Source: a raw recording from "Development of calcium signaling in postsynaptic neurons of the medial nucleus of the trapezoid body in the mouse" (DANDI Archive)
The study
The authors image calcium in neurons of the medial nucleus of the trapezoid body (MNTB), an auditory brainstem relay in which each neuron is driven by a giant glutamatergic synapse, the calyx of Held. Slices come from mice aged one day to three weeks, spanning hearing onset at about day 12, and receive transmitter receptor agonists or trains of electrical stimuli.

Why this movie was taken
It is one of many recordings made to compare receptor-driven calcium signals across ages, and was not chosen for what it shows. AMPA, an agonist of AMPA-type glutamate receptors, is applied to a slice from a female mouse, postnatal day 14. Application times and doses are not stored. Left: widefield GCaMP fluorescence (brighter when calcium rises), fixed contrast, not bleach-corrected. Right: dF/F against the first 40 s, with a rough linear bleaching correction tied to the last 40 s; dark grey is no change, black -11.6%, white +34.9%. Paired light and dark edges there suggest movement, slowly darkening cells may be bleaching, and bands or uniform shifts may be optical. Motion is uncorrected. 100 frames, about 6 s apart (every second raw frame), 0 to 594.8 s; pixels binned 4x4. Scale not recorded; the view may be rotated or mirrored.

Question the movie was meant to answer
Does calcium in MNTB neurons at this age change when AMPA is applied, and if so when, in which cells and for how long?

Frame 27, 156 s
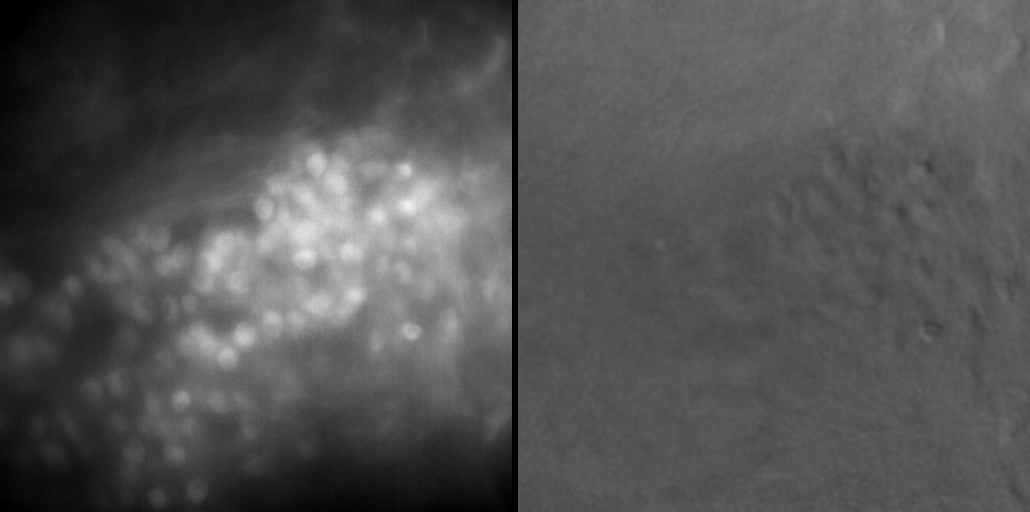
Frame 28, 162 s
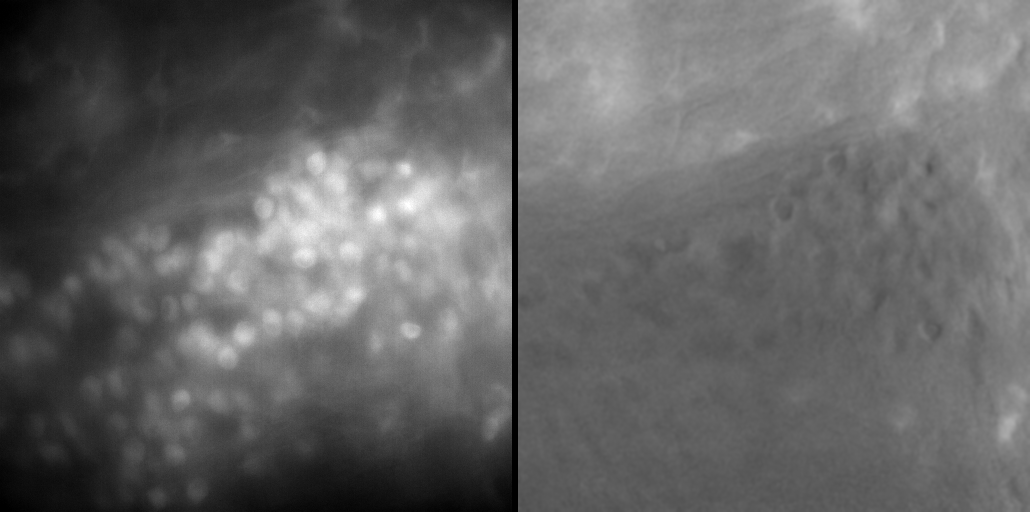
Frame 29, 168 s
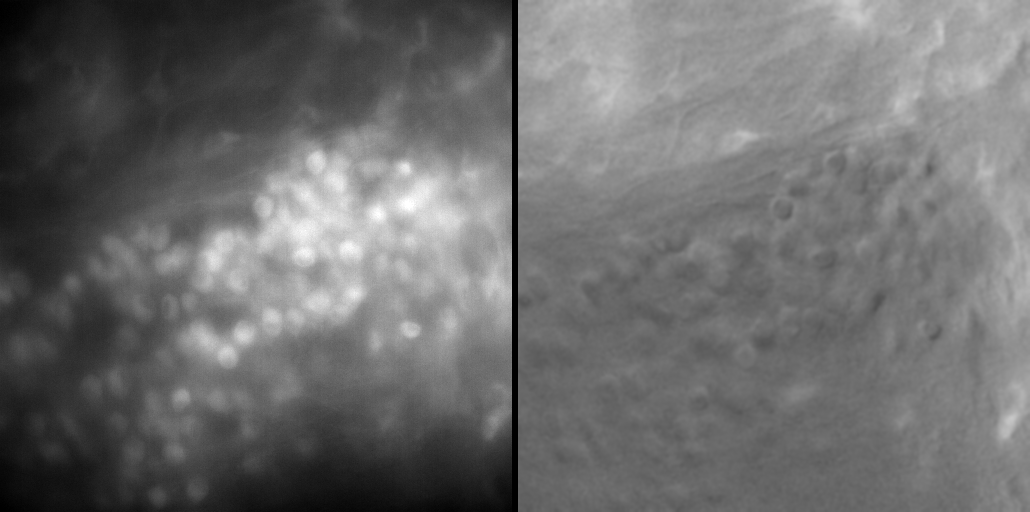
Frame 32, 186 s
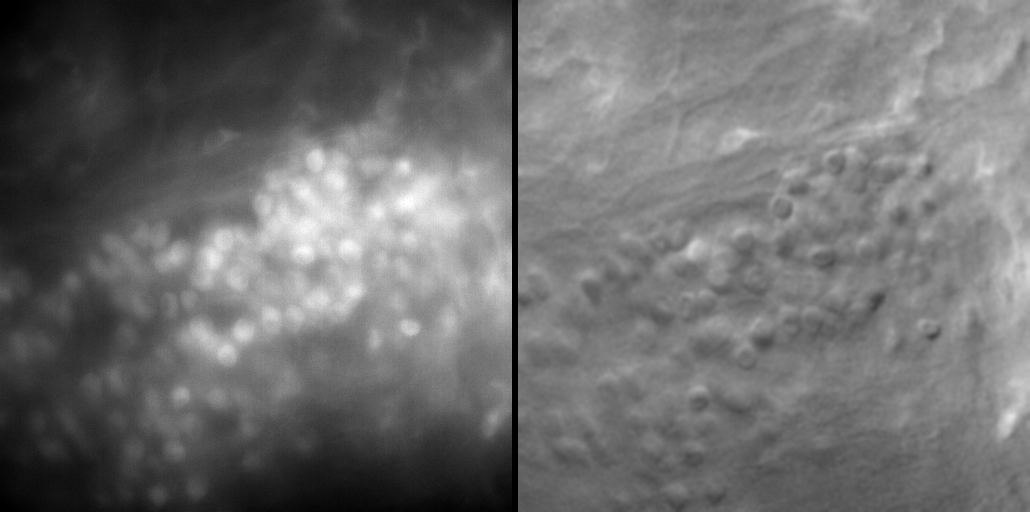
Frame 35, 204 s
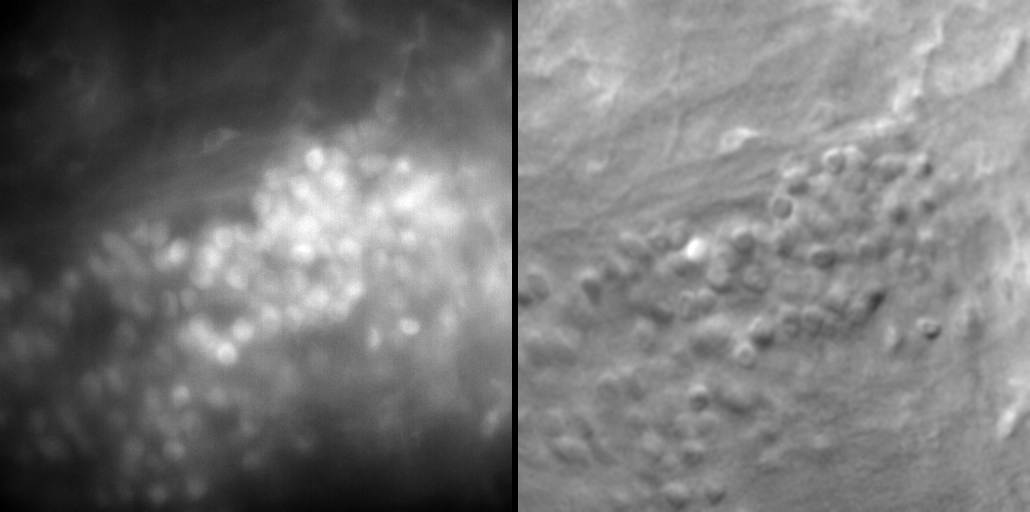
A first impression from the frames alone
Tissue beside the MNTB rises fast and levels off, while the neuron-rich band keeps climbing slowly. Seen: the outside tissue goes from about 3-7% dF/F at 150-156 s to about 15-17% by 162-168 s, then gains only a few per cent more by 234 s. The band is at about 9% at 168 s and roughly doubles to about 19% by 234-240 s. The step in dF/F follows the band's edge. A dim baseline would exaggerate the size of the outside signal, but a constant scale factor would not make one side level off while the other keeps climbing. Inference: two compartments may respond with different kinetics, for example neurites or glia beside the nucleus that load and saturate quickly, and MNTB cells or their neuropil that load slowly behind potassium currents and buffering.

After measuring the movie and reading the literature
Tissue beside MNTB responds before the nucleus
In one brain slice given a glutamate-like drug, calcium signal in the tissue along one side of a hearing nucleus jumped within about 12 seconds and then rose only a little more, while the nucleus itself started at the same time but kept climbing for more than a minute; no other AMPA recording opened clearly repeated this.

The MNTB is a compact group of glycinergic neurons embedded in other glycinergic tissue. GCaMP6f here is driven by GlyT2-Cre, so neighbouring inhibitory neurons should carry it too. The first reader saw tissue above the band brighten quickly and level off while the band kept climbing.

In this one slice the pixels bear that out. Both regions begin at about 150 s. Outside tissue reaches 14.9% by 162 s, 16.8% by 168 s and 20.6% by 234 s. The dense band is at 10.4% at 168 s and 19.2% at 234 s. In raw counts outside gains about 130 from 150 to 168 s and about 7 afterwards; the band gains about 110 and then about 90. The contrast survives in-plane motion correction. After bleaching correction the outside plateau is only partial, still gaining 3.8 points.

The limits come first in reading it. The full pattern appears in 0 of 5 other movies. The same subject's NMDA recording shows an early upper side (t50 169.5 against 202.3 s), but that signal is smaller, sags and lies in flickering rows. In 2 of 2 P7 AMPA movies the outside responds three to five times more strongly but no earlier. In 2 of 2 other P14 AMPA movies timing runs in smooth gradients, as wash-in would give.

The sharp edge in the early dF/F image is mostly a division effect. On the dense side the fast raw jump crosses the upper border almost unchanged, and the slow rise is what begins there. The slow signal is not stronger in 43 cell bodies than around them, so slow loading of MNTB cell bodies is not shown. The fast signal is one-sided and also present along the right edge.

Wash-in is disfavoured here because timing is flat outside, changes within about 90 px and shares its onset and fall, but it is not excluded. Nor is axial movement during the slow phase.

By eye, a few stellate, branching shapes outside the band brighten, matching GlyT2 neurons described around the MNTB. I think such neurons and neurites give the fast signal, at about even odds. Spiking, receptor type and buffering as causes are untested; the paper's 0 of 4 MNTB cells spiking to AMPA at P14 is only compatible.

The nearest work opened is the early calcium response of a neuron subset in hippocampus. The source paper measures MNTB cell bodies only and, in what I read, does not report this. It is a modest regional difference of a known kind, and a caution that widefield ROIs in this nucleus may include fast light from elsewhere.

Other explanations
1. Drug wash-in order or penetration (about 22%). For: 2 of 2 other P14 AMPA movies show timing gradients of about 10 s; here the upper and right parts lead and the left band is latest. Against: t50 is flat outside (158-159 s) and changes mostly within about 90 px; onset and fractional fall are shared; delay alone does not turn a near-plateau into a 70 s climb. Slow penetration into a dense nucleus remains possible.

2. Optical change, focus or swelling (about 15%). For: drift and band sharpness grow with the slow phase. Against: raw counts averaged over large areas rise by about 90 in the band and about 7 outside, and in-plane correction keeps the contrast. Axial movement is not excluded.

3. Glia, vessel-associated or leaky expression outside (about 8%). For: winding bright strands at the upper right. Against: GlyT2-Cre expression and neuron-like shapes.

4. Dim-baseline or scale effect. Rejected for the kinetics by raw counts; accounts for much of the sharp edge in the early dF/F image.

5. Indicator or camera saturation outside. Unlikely: outside still rises to about 21% and the right edge to 25%; 0.24% of pixels at most were clipped in the frames checked.

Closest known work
Nearest: PMC12839610 (opened, passages). Same kind: in hippocampus, a subset of neurons (GABAergic, with calcium-permeable kainate/AMPA receptors) shows calcium rises before the others to domoate, glutamate or KCl, by about 80 s for domoate in slice. Differs: identified by receptor type and transmitter; here both compartments are glycinergic, onset is shared and only the rise differs. Left as new: only the regional kinetic contrast beside the MNTB, in one slice.

PMC13679670 (opened; source paper). Same preparation, drug and AMPA-evoked MNTB calcium at P14. In the parts read, no measurement outside MNTB and no rise-time comparison.

PMC4114201 (opened, passages). GlyT2-GFP neurons in VNTB, SPN and LNTB around mouse MNTB, including P14. Anatomy for the outside signal.

PMC4162373 (opened, passages). GlyT2 innervation of LSO and SPN, partly from non-MNTB sources. Anatomy only.

PMC6788192 and PMC12509198 (not opened; search-result abstracts only). Glial AMPA-receptor responses, relevant to the glial rival.

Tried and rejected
Scale or dim-baseline explanation: raw counts reject it for kinetics, but it explains much of the sharp early edge. In-plane drift: rejected by motion correction. Top/bottom flicker: rejected, the fibre ROI has the same shape. Clipping: negligible in frames checked. Simple wash-in front: disfavoured, not excluded, by the t50 profile; evident in other2 (t50 165.5 -> 173.2 -> 178.4 s across the field). Soma-specific slow loading: looked for and not found.

Processing: raw counts were rebuilt from 8-bit frames; the gamma direction was chosen by fit to the dF/F panel (r 0.983 versus 0.968), and camera offset is unknown. Every second raw frame is kept, so the step is resolved by only 1-2 frames and lags under about 6 s are not trusted. The bleaching correction alters the late slopes, so both corrected and uncorrected values are given. ROI averaging mixes cells, neuropil and out-of-focus light; it could blur the border but not create two time courses from one.

The script in a check stopped in the NMDA movie's lower ROI; a check supplied the missing regions. A planned component decomposition did not run. The raw-file session label (25-069-1/25_069_3) and subject id (25-069-2) differ, so "same subject" rests on the caption.

